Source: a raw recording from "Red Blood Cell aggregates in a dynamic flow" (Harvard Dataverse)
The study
The authors developed automatic detection of red blood cell aggregates in microchannel flow. Human cells in their own plasma are sheared by a co-flowing stream. The collection has one recording for each of two samples, three hematocrits (5, 10, 15%) and five flow rates (5 to 35 µL/hr). Sample and temperature are confounded (#6 at 23 °C, #11 at 37 °C).

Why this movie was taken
It is the 10% hematocrit, 35 µL/hr condition of sample #11 at 37 °C; listed shear rate 78.6/s. Transmitted light, 20X, one panel cropped to the blood layer (entraining fluid above, wall below; inferred). Only the processed video exists. The tint codes detected size in each frame, indigo/blue smallest to red largest (order inferred, limits unknown); it is not a stain or identity. Black circles appear to mark centroids. Touching or overlapping cells may be tinted as one object, so a colour change need not mean binding or break-up. 60 frames, 0.125 s apart, 0 to 7.4 s, subsampled from 160 frames/s; about 0.54 µm/pixel (inferred). Flow is right to left (inferred). Cells move more than their diameter between frames, so individuals may not be trackable. Motionless specks are probably dirt. No stimulus is recorded; time since flow onset is unknown.

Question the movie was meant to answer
What sizes of red cell objects does the method detect in this flow condition, and how do they vary across frames?

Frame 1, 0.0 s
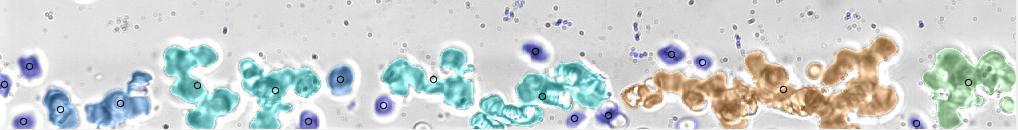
Human red cells suspended in their own plasma are travelling along a microchannel wall, dragged by a faster stream beside them. Red cells are flexible biconcave discs about 8 µm across. At low shear, plasma proteins, chiefly fibrinogen, let them adhere face to face into rouleaux, which branch into larger clumps; whether this works by bridging or depletion is still debated. Shear opposes this weak, reversible attraction by pulling contacts apart, while also driving new collisions. The experiment asks what object sizes persist at 10% hematocrit and a listed 78.6/s, which lies above the 1–50/s that related work took as the aggregation range (PMC6053157).

At this moment the suspension is strongly mixed in size. Isolated cells, ranked smallest by the detector, travel beside clumps of several cells and one branched, upper-class object roughly 150 µm long. Striped textures in some clumps near the wall suggest stacked, rouleau-like cells, and plasma gaps separate neighbouring clumps. The close-up shows two separate cells just above an irregular chain of crowded cells. The largest object is probably several clusters touching or overlapping in projection, so it may overstate what is truly bound, while ring-shaped cells left untinted near the wall show that detection can also miss cells. One frame cannot show whether contacts are forming or breaking.

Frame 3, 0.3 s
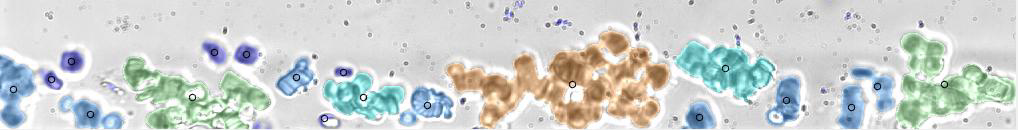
The blood layer advances with much the same spread of aggregate sizes. From 0.1 to 0.3 s a large upper-class network, about 120 µm long, and a mid-class cluster ahead of it both move roughly 80 µm, about 0.65 mm/s, and the network's detected area hardly changes. They are plausibly the same objects, since at that speed most of the cells stay within the 550 µm view from one frame to the next. Their lobes do not match cell by cell, so turning in the shear, or gaining and losing a few cells, cannot be excluded.

Face-to-face adhesion therefore seems to survive this passage: a small, curved, ridged cluster ahead of the largest object looks like a bent rouleau. The large object is an open network with plasma-filled gaps, probably short stacks joined at few contacts. Its bound size remains uncertain, because at 0.1 s the detector grouped clumps across clear plasma, placing one centroid in the gap. Several single cells ride at the faster-stream edge, perhaps because shear strips or isolates them there, but others travel near the wall.

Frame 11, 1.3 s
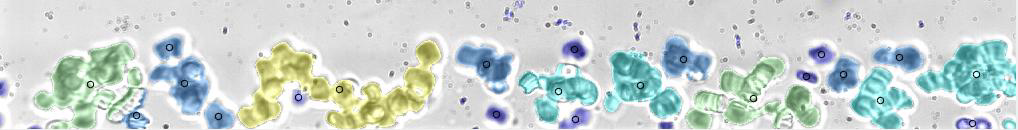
The largest detected aggregates come and go within a few frames. A branched, top-class object about 135 µm long at 0.4 s is followed by upper-class networks of about 120–150 µm at 0.5 and 0.6 s. At 0.8 s nothing exceeds the middle classes, at 1.0 s a network about 110 µm long is present, at 1.1 s there are again only mid-class and smaller clusters, and at 1.3 s a chain is roughly 110 µm long. The 1.0 s network lay too far from the leading end of the view to have left it by 1.1 s at the speed seen earlier. Its cells were probably regrouped into smaller detected objects, by loosening contacts, by turning, or by the detector alone, so shear-driven break-up is possible but not shown.

Face-to-face adhesion is clearer now: banded stacks of several cells, typical of rouleaux, occur both alone and as arms of clumps. The chain at 1.3 s joins lobes through narrow necks, probably its weakest points under shear, though some may be mere overlaps. Single cells appear as round discs or narrow rods, consistent with different orientations in the flow.

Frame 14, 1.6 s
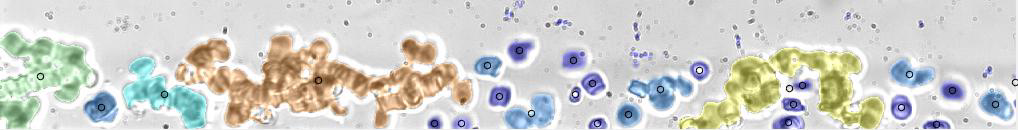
A large red cell network now passes with enough continuity to be followed. At 1.4 s two upper-class aggregates are present, the second about 125 µm long with a mid-class cluster just ahead of it. At 1.5 s a top-class object about 160 µm long occupies the place that pair would reach, and at 1.6 s a network of the same length follows in turn. Its trailing end advances about 125 µm each frame, near 1 mm/s, and it keeps a dense body with a thinner tail. It is therefore probably one aggregate carried along. Its rise to top class may only mean that the detector joined it to its neighbour, so growth under shear is not shown.

Binding is patchily shared among the red cells. The network at 1.6 s has banded arms joined around plasma gaps, yet mostly single cells and small groups follow it, before a second network about 110 µm long. Perhaps networks gather neighbours upstream and leave sparse plasma between them, though chance spacing would also fit.

The 1.5 s maximum is inflated, since a clear plasma gap and a separate clump near the wall fall within one detected object. Conversely, a ring-shaped cell at a clump's edge is left untinted at 1.6 s, so detected size can also err low.

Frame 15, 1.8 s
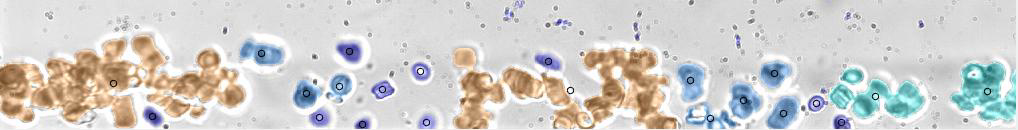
The same large network probably still leads the layer, separated from the next by a sparse stretch of single cells and small groups. Its trailing end has moved on by about 120 µm, again near 1 mm/s. At least 130 µm of it remains, cut off by the view, and it is crowded with overlapping discs and stacks. Adhesion, or close packing, therefore remains common in this part of the stream.

The whole sequence of large aggregate, sparse plasma and second large aggregate is carried along with it, the second by about 110 µm. Lobes shift within both objects, so turning in shear is likely. Neither growth nor break-up can be inferred, even where the tint has changed.

The second large object, about 120 µm long, is probably several neighbouring clusters: a short banded stack lies between two lobes, with clear plasma around it and the centroid close to a gap. Behind it, small groups and mid-sized, loosely joined clusters follow, consistent with the patchiness described earlier.

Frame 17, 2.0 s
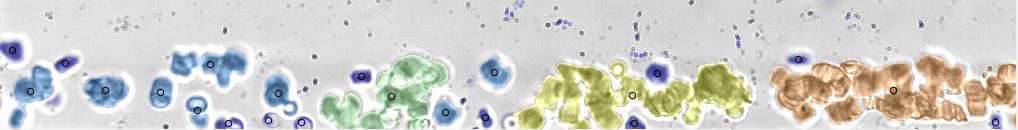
The passing blood is sparser at its leading end, with crowded networks behind. At 1.9 s single cells and clusters up to the middle classes dominate, with one network about 110 µm long. By 2.0 s single cells and small clusters precede a mid-class clump, then two networks about 130 µm long, the last cut off by the view. The first of these could be the 1.9 s network, advanced by about 130 µm. Its banded stacks again indicate face-to-face adhesion.

The arched aggregate seen at 1.8 s has no convincing counterpart at 1.9 s, although at about 1 mm/s its cells should still be in view. The stretch where it should be holds only small groups and single cells. The arch may have come apart there, or its loosely grouped pieces may simply have been detected separately; two frames cannot decide. The listed 78.6/s would mean about ten units of strain between frames and about 3 mm/s at the edge of this roughly 40 µm layer. The networks move at only about a third of that, so the strain they feel is probably smaller, though still enough to turn them or rearrange loose contacts.

Plasma gaps within the middle network at 2.0 s suggest weakly joined or merely adjacent clusters.

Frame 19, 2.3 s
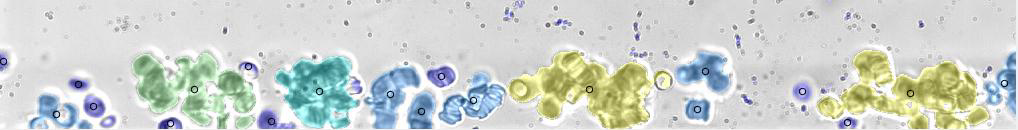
The red cells in the train of large networks are still in view at 2.3 s, but they are now detected as more compact, mid-to-upper-class clusters. At 2.1 s single cells and small groups lead, followed by an arched chain and two upper-class networks, each about 120 µm long. By 2.3 s the four biggest objects measure roughly 45 to 95 µm. At the 0.6 to 1 mm/s seen so far, the two networks cannot have left, and the stretch they should occupy is covered by nearly as much cell area as before. The smaller sizes therefore reflect regrouping of much the same cells, by loosened contacts, turning or the detector. The outlines do not show which.

The clusters differ in how their cells are packed. At 2.1 s the arch runs as a row of rounded cells meeting at narrow contacts around open plasma, probably an easily bent arrangement. At 2.3 s one cluster is dense and nearly gap-free, perhaps because rotation in shear folds chains into compact forms, though overlap in depth could look the same. Ridged short stacks persist beside it, so face-to-face adhesion is not confined to large networks. A ring-shaped cell trailing the middle network shares its tint despite an apparent plasma gap, slightly inflating its size.

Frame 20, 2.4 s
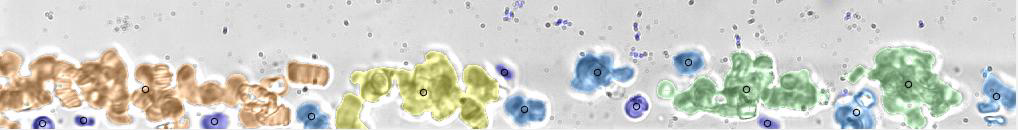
A much larger red cell network is now detected at the front of the layer, at least 150 µm long and cut off by the view, with mid-to-upper-class clusters about 60 to 90 µm long behind it. Fresh blood enters only at the trailing end, and at about 0.6 to 1 mm/s these leading cells were already in view at 2.3 s, when that stretch held separate compact clusters. The clusters may have closed up or overlapped as they turned, or the detector may have joined neighbours. Lasting adhesion between them is not shown, because the outlines cannot be matched securely.

The clearest evidence for face-to-face adhesion so far is a straight, banded rouleau about 20 µm long and roughly one cell diameter wide, probably several discs seen edge-on. Its long axis lies nearly along the flow near the faster-stream edge. In other work, elongated particles in shear tumble and linger near flow alignment, which could explain this pose, but one frame cannot show rotation.

Clear plasma surrounds this rouleau, yet it shares the network's tint and has no centroid of its own. The detector probably merged them, adding about 20 µm to the network's apparent length. Whether the rouleau broke off or was never attached cannot be told.

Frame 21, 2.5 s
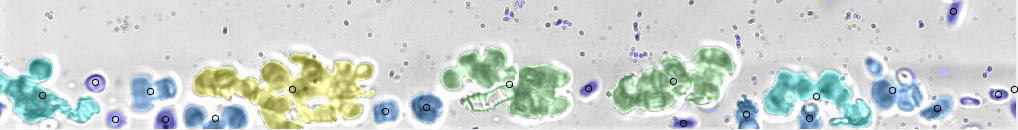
The large network has mostly passed out of the leading end of the view, and red cell aggregates of mid-to-upper class follow, roughly 55 to 100 µm long, with single cells and small groups between them. The sequence of size classes partly repeats that at 2.4 s. Three clusters keep their rank and their detected areas within about 15%, so they are plausibly the same ones carried along. They would have travelled unequally, about 70 and 125 µm, as clusters at different depths in a sheared layer could. Their internal cell patterns differ, so they have probably turned, and exchange of cells cannot be excluded.

Rouleaux persist inside the mid-class clusters. One cluster carries a straight, banded stack about 28 µm long, which meets a dense lobe at its trailing end; this resembles a rouleau joined to a clump, though overlap in depth is possible. The tilted, compact cluster behind it also has banded cells, so dense clumps are probably built partly from stacks.

In the close-up, a small group combines a rounded cell with narrower, waisted profiles, probably cells tilted towards edge-on. The adjoining ring-shaped cell is largely untinted, so the group's detected size may be too low.

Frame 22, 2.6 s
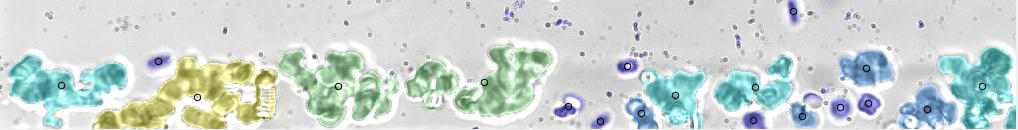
Face-to-face adhesion again survives in the passing layer. A ladder-like rouleau about 27 µm long stands nearly across the flow at the trailing end of the roughly 95 µm upper-class network, directly ahead of a mid-class cluster. It resembles the 28 µm stack at 2.5 s, which lay nearer the flow direction. It could be that stack turned as its aggregate tumbled, since the layer is sheared between frames, but the surrounding lobes do not match well enough to prove it.

The order of size classes again repeats that at 2.5 s. The network and the cluster behind it keep their detected areas within about 7% and their lengths within a few micrometres, so these aggregates probably persist across the step. Matching by rank requires unequal travel of roughly 50 to 100 µm, which different positions in the shear could produce. Their lobes have changed places, so some internal rearrangement is likely.

In the close-up, the red cells overlap in a compact lobe with a plasma notch between two arms. A smaller lobe ahead of it shares its tint and meets it narrowly, if at all, so the combined 78 µm length may be inflated. Smaller clusters and single cells follow.

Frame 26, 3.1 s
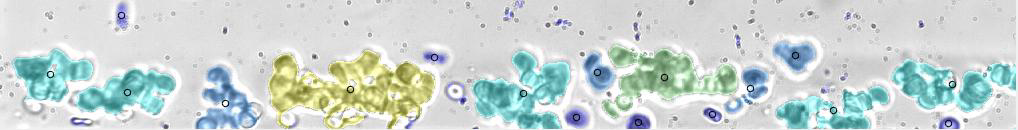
The red cell layer carries in its longest detected network yet, and the cells of that network are then detected in smaller pieces. At 2.9 s top-class, rouleau-like chains span at least 230 µm and are cut off by the view. At 3.0 s the stretch they should have reached holds a network about 150 µm long followed by separate mid-class clusters, and at 3.1 s the largest object is about 90 µm. Loosely joined parts may have separated or turned, or the detector may have divided them, so break-up is possible but unproven. Adhesion persists as banded stacks: at 3.0 s one cluster bears a rouleau arm about 34 µm long. A cluster of similar form at 3.1 s, about 75 µm further on, has a shorter banded arm, possibly the same one tilted or shortened.

A lone, probably red, cell in the entraining fluid can be followed throughout, advancing a steady 90 µm per frame, or 0.7 mm/s. That agrees with the 0.6 to 1 mm/s of the plausible matches within the layer, and supports reading the partly repeated order of size classes as the same clusters advancing.

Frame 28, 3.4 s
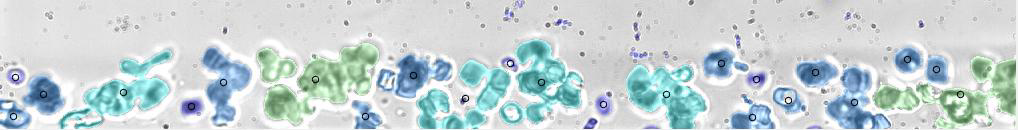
The passing blood shifts from large red cell networks toward smaller clusters and single cells. The upper-class network, about 88 µm long at 3.1 s and 103 µm at 3.3 s, may be the same one, extended or turned. By 3.4 s the biggest complete object is about 64 µm, with another of at least 75 µm cut off by the view. Here the change is mainly replacement: the network lay at the leading end at 3.3 s and flowed out, while a mid-class cluster with a thin cell above its trailing side plausibly appears in both frames, about 75 µm further on.

If the network is the same from 3.1 to 3.3 s, it moved about 125 µm in one frame, faster than the lone cell's 90 µm, as cells at different heights or depths may.

Adhesion still takes different forms. At 3.3 s a banded rouleau about 23 µm long lies near the wall, grouped with a cluster despite a plasma gap. In the close-up at 3.4 s, a rounded cell narrows into a rod-like profile, perhaps an edge-on or stretched partner. Only a faint neck links the pair to its cluster, probably a weak contact or mere proximity.

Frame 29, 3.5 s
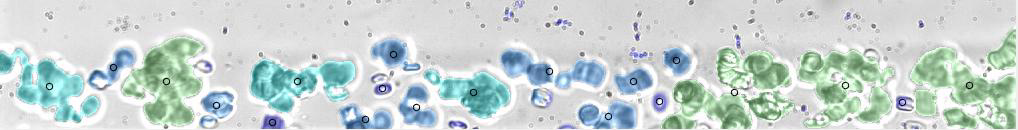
The passing layer carries in a crowded stretch of upper-class red cell clusters behind a sparser run of smaller groups and single cells. Three such clusters, about 62 µm, 46 µm and at least 59 µm long (the last cut off by the view), now follow one another closely, consistent with the patchiness seen earlier rather than growth.

Near the leading end, cells form a compact cluster nearly 50 µm both along and across the flow. It could be the 64 µm cluster of 3.4 s after advancing about 80 µm and turning, but its lobes do not match securely, so compaction by shear is only a possibility.

In the close-up, a teardrop-shaped red cell points towards a plasma notch in this cluster. It may be drawn out by a weak point contact, or simply tilted beside it. Only part of it is tinted and it has no visible centroid, so the detector probably undercounts this cell. The first trailing cluster is likely overcounted, because its centroid falls between lobes separated by plasma.

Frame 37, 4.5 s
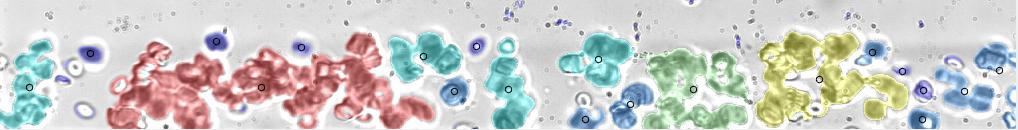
Flow carries in another train of large red cell networks. Upper-class networks about 100 to 120 µm long pass at 3.6 and 3.9 s. From 4.0 to 4.1 s a chain arching over plasma plausibly advances about 100 µm; if it is the same network, more of it entering view explains its rise to top class, at least 190 µm long and cut off by the view. At 4.3 s the stretch it should have reached holds two mid-to-upper-class networks of about 95 to 100 µm, lying end to end. Top-class networks of about 150 and 175 µm follow at 4.4 and 4.5 s. Such rises and falls while much the same cells are in view suggest that loosely touching clusters are grouped differently from frame to frame, so neither growth nor break-up is shown.

Face-to-face adhesion appears to hold long arms: at 3.9 s a banded, rouleau-like arm about 40 µm long lies along the flow at the faster-stream edge, and at 4.3 s a straight banded stack of similar length lies within a network. Weaker contacts probably join such parts. In the close-up at 4.0 s, a red cell tapers towards a neighbour, perhaps stretched at a point contact, although tilt could look the same. The 4.5 s network likewise narrows between dense lobes, while single cells travel beside it.

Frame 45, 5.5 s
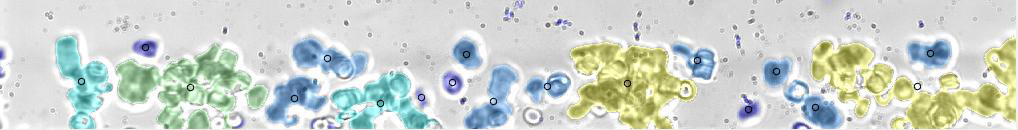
The red cell layer passes from its long network at 4.5 s into a stretch of medium and large aggregates. The biggest complete objects are about 95 µm long at 4.6, 4.9 and 5.0 s, 140 µm at 5.1 s and 100 µm at 5.4 s. At 4.8 s an upper-class, open network at least 160 µm long is cut off by the view. At 5.5 s a dense cluster is about 70 µm long, with another of at least 108 µm behind it, also cut off. This non-monotonic sequence argues against progressive break-up. New networks entering and neighbours being regrouped would both produce it.

Adhesion persists in jointed form: the 5.1 s network carries a curved, banded, rouleau-like arm about 35 µm long. The compact cluster at 5.5 s could be the elongated one of 5.4 s folded by shear, but its lobes do not match securely.

A squarish single cell at the faster-stream edge can plausibly be followed from 4.6 to 4.9 s at a steady 0.6 mm/s. A rounder cell trails it by the same distance at 4.6 and 4.9 s but is not seen there at 4.8 s, so the two may not be a lasting pair. In the close-up at 5.0 s, a compact lobe is grouped across plasma, so its detected size is probably inflated.

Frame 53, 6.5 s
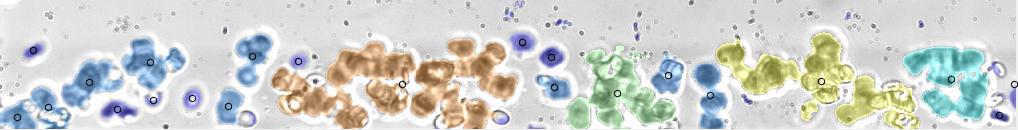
The red cell layer keeps delivering large aggregates, without a lasting shift towards bigger or smaller ones. Upper-class networks about 105 to 125 µm long pass from 5.6 to 6.1 s, with a top-class network about 165 µm long at 5.8 s, the largest of this stretch. At 6.4 s no object exceeds about 75 µm, although the layer is crowded, and at 6.5 s a network about 130 µm long is present. Two closely spaced clusters at 6.4 s together span about 135 µm and could be that network after advancing about 95 µm. Their lobes do not match securely, so regrouping by the detector is as plausible as joining.

Face-to-face adhesion produces its longest straight rouleau so far at 6.4 s: a banded stack roughly 50 µm long, lying nearly along the flow at the faster-stream edge. It shares its tint with shorter stacks across plasma gaps. Contacts elsewhere look weaker: in the close-up at 5.6 s, a short banded stack narrows to a neck at its neighbour, perhaps a point contact under tension, though tilt or overlap could mimic this. At 5.8 s a small spiky profile beside the top-class network is probably a crenated red cell, grouped with it across plasma.

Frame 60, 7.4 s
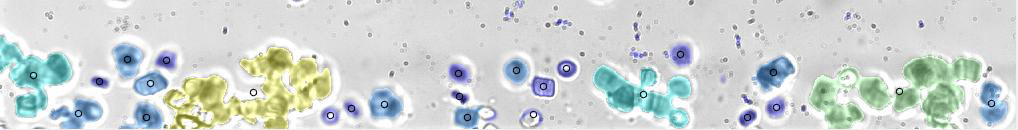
Red cell aggregates here show enough continuity to suggest that some apparent size changes come from how neighbours are grouped. A lone cell behind the 130 µm network at 6.5 s keeps its height and trailing position through 6.8 s, advancing a steady 80 to 90 µm per frame, about 0.7 mm/s. Ahead of it, the network is probably the pair of abutting clusters at 6.6 s, which together span the same length, so its drop in size class need not mean break-up. By 6.8 s that pair is detected as one object again. Likewise, two neighbours about 60 and 66 µm long at 6.6 s plausibly become one 119 µm chain at 6.8 s; narrow contact or overlap would suffice.

Face-to-face adhesion persists: in the close-up at 7.1 s, a banded stack roughly 20 µm long lies within a network around plasma gaps. The layer then becomes sparser, and by 7.4 s many single cells separate two networks about 90 µm long. The recording ends with this patchiness continuing and no sustained trend in aggregate size.

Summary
Human red cells in plasma travel along a wall, dragged by a faster co-flowing stream. In other work, plasma proteins, mainly fibrinogen, promote weak, reversible face-to-face adhesion; shear pulls contacts apart but also brings cells together. Here single cells, short banded rouleaux and branched networks around plasma gaps coexist from 0.0 to 7.4 s, so adhesion probably persists in this flow.

Objects of the two highest size classes appear in about half of the frames. One network, about 125–160 µm long, can be followed from 1.4 to 1.8 s at roughly 1 mm/s. The largest detected object (at least 230 µm) passes at 2.9 s, and others reach about 150–200 µm at 4.1–4.5 and 5.8 s. Nothing exceeds the middle classes at 0.8, 1.1, 3.4 and 3.5 s. The layer drifts at about 0.7 mm/s, so only about a sixth of the view is new in each frame. Many swings in size from one frame to the next therefore reflect regrouping of cells already in view, by the detector, by turning or by loosened contacts. Aggregate size shows no sustained trend, and neither binding nor break-up is established.

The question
The movie answers this partly. Detected objects range from single red cells to networks commonly 90–150 µm long, occasionally above 190 µm. Their mixture varies strongly: an upper-class network at 0.0 s, two large ones at 1.8 s, mid-to-upper classes at 2.5 s, crowded clusters of about 45–70 µm at 3.5 s, and sparse single cells between two networks at 7.4 s. Detected areas suggest fixed class limits, the second-highest class covering about 2,700–4,000 µm² and the highest more (scale inferred). The size ranking is usable, but true bound size is not. At 1.8 s and 7.4 s centroids lie in or beside plasma gaps within grouped clusters, while at 3.5 s some cells are only partly tinted. One recording cannot isolate the effects of flow, hematocrit or temperature.

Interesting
1. Detected size changes faster than the blood is replaced. The cell-covered area stays correlated for about 0.4 s, roughly as residence in the view predicts, but the largest size hardly does so beyond one frame. The 2.1–2.4 s and 2.9–3.1 s sequences show large networks, then smaller clusters in the same moving stretch. Loose contacts may open and close, or grouping may flicker. Sparse stretches do occur, and the authors report local hematocrit variations (PMC6053157), but frames with large objects do not cluster beyond chance. Track single networks at the full 160 frames/s, with a gap-sensitive outline.

2. The aggregates may feel less shear than listed. Cells near the wall move about 0.26 mm/s, those at the faster edge about 0.7, and some clusters near 1 mm/s, which gives roughly 10–30/s across a layer about 40 µm deep. In the same group's setup, shear came from bead velocimetry at the channel mid-plane, and its reported settings also imply about 1 mm/s at high flow (PMC6053157). Lower shear could help rouleaux survive. Confidence is moderate: scale and frame interval are inferred, and imaged cells lie at unknown depths. Compare the bead profiles with cell speeds in the full-rate record.

3. Networks look like stiff stacks joined by weak necks. Banded rouleaux are fairly convincing (2.5 s; about 40 µm long at 4.3 s and 50 µm at 6.4 s), whereas tapered cells at contacts (3.5, 4.0 s) may be stretched or merely tilted. Necks might be where networks bend or fail. Follow single networks at higher magnification during shear steps, with fibrinogen varied or cells washed into buffer.

